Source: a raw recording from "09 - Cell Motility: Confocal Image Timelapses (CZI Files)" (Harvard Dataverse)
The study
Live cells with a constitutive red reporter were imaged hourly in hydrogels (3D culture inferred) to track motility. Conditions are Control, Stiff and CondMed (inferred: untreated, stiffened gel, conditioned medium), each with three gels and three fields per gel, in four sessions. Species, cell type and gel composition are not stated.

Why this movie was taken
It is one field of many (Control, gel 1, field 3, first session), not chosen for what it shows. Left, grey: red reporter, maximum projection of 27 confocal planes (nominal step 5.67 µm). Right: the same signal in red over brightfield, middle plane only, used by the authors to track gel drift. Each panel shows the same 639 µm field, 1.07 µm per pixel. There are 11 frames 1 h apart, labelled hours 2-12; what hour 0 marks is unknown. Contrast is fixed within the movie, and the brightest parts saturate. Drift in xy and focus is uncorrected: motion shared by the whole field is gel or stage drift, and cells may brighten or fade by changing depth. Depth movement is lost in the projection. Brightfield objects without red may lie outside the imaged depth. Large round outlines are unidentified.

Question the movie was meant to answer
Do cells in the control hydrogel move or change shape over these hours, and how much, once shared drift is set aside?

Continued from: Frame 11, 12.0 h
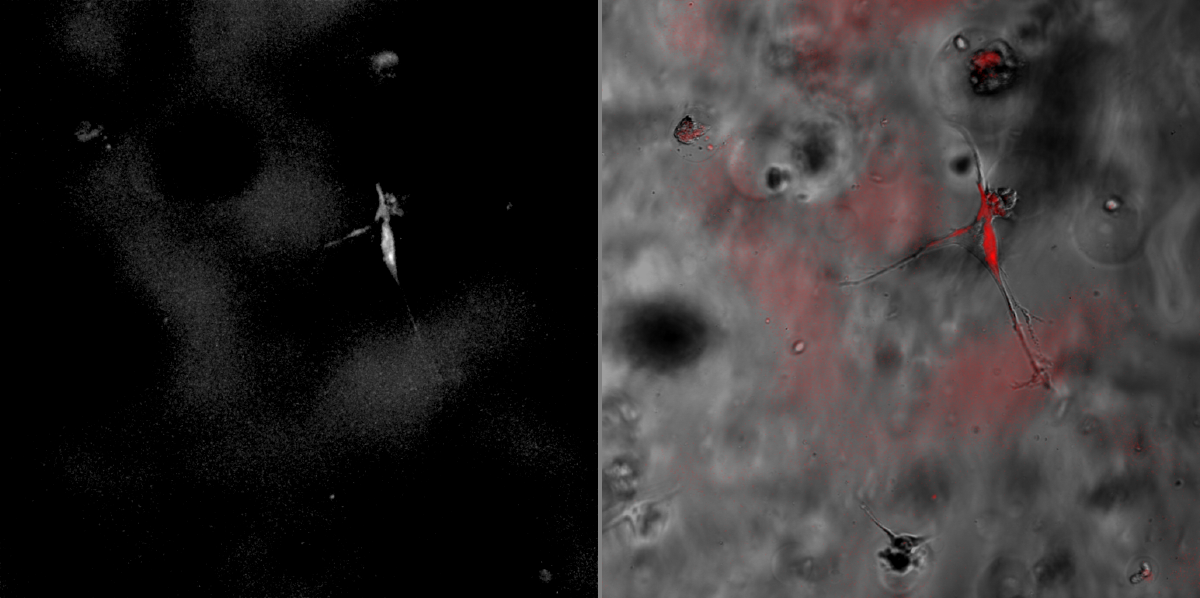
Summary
A spread cell in a gel grips the matrix with several arms, and its body moves only when contraction and traction become unequal. The long spindle cell filled its whole arm with reporter out to the branched tip at 2 h. Between 3 and 5 h, reporter entered the neck and the process beside the ragged mass. The bright rear of the body meanwhile retreated along the arm at nearly every hour, by about 70-75 µm in all. The arm's share of the spindle's reporter fell from more than half to about 6%, and at 12 h most of it sat in a short, bright body near the junction.

Brightness rises to 9 h, dips at 10 h, recovers at 11 h and dips again at 12 h in this and three other control fields, so that pattern is imaging. The redistribution continues through both bright and dim hours, and brightfield keeps the arm in view, so dimming or defocus is unlikely to explain it. The branched tip and side-arm tip stayed close to their starting places, while the side arm lost thickness. The process beside the mass kept its length until 8 h and then gained roughly 20-30 µm in brightfield. Reporter-positive compact cells never spread.

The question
The movie answers this partly. After removing about 11 µm of cumulative drift, the spread cell changed shape: its reporter-weighted centre shifted about 40 µm toward the junction (2, 6 and 12 h), or roughly 4 µm per hour, and its process there lengthened (8, 9 and 11 h). Its other two anchors held, so this is redistribution or early body translocation, not completed migration. Centroid tracking would count it as movement; tip tracking mostly would not. The compact cells mainly followed drift, except for displacement, reshaping and signal loss in the upper one. One spread cell, hourly sampling and lost depth information cannot establish how control cells behave generally, and this movie shows no other condition.

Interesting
1. The spread cell first moves its contents toward the junction and only later, from 9 h, lengthens the process there, while the opposite arm thins but stays attached. This could be slow migration limited by rear release. In other 3D matrices, RhoA-driven contractility retracts the rear of fast-moving cells [PMC6863396], and dermal fibroblasts in synthetic gels are multipolar with adhesion protein at protrusion tips [PMC3857815]; whether either applies here is unknown. I am fairly sure of the redistribution, much less of the mechanism. Nuclear, actin and adhesion markers, faster imaging and myosin inhibition would test it.

2. The dark body near the lower edge, with almost no reporter, already has a process about 45-50 µm long at 2 h. From 6-7 h that process straightens and thickens near its base, with at most about 10 µm of extra reach, and an arched edge appears briefly at 7 h. It may be a living cell with a silent or weak reporter, which reporter-based tracking would miss. I am moderately sure of the reshaping, though focus could contribute. A viability dye and brightfield z-stacks would test it.

3. The upper compact cell's reporter lags the shared drift by about 10 µm and changes shape, and from about 8 h loses more than half its signal. It may roll in a loose pocket, contract without gripping, or be dying and leaking reporter. My confidence is high in the signal loss and low in its cause. Membrane, nuclear and viability labels, with beads in the gel, would separate these.

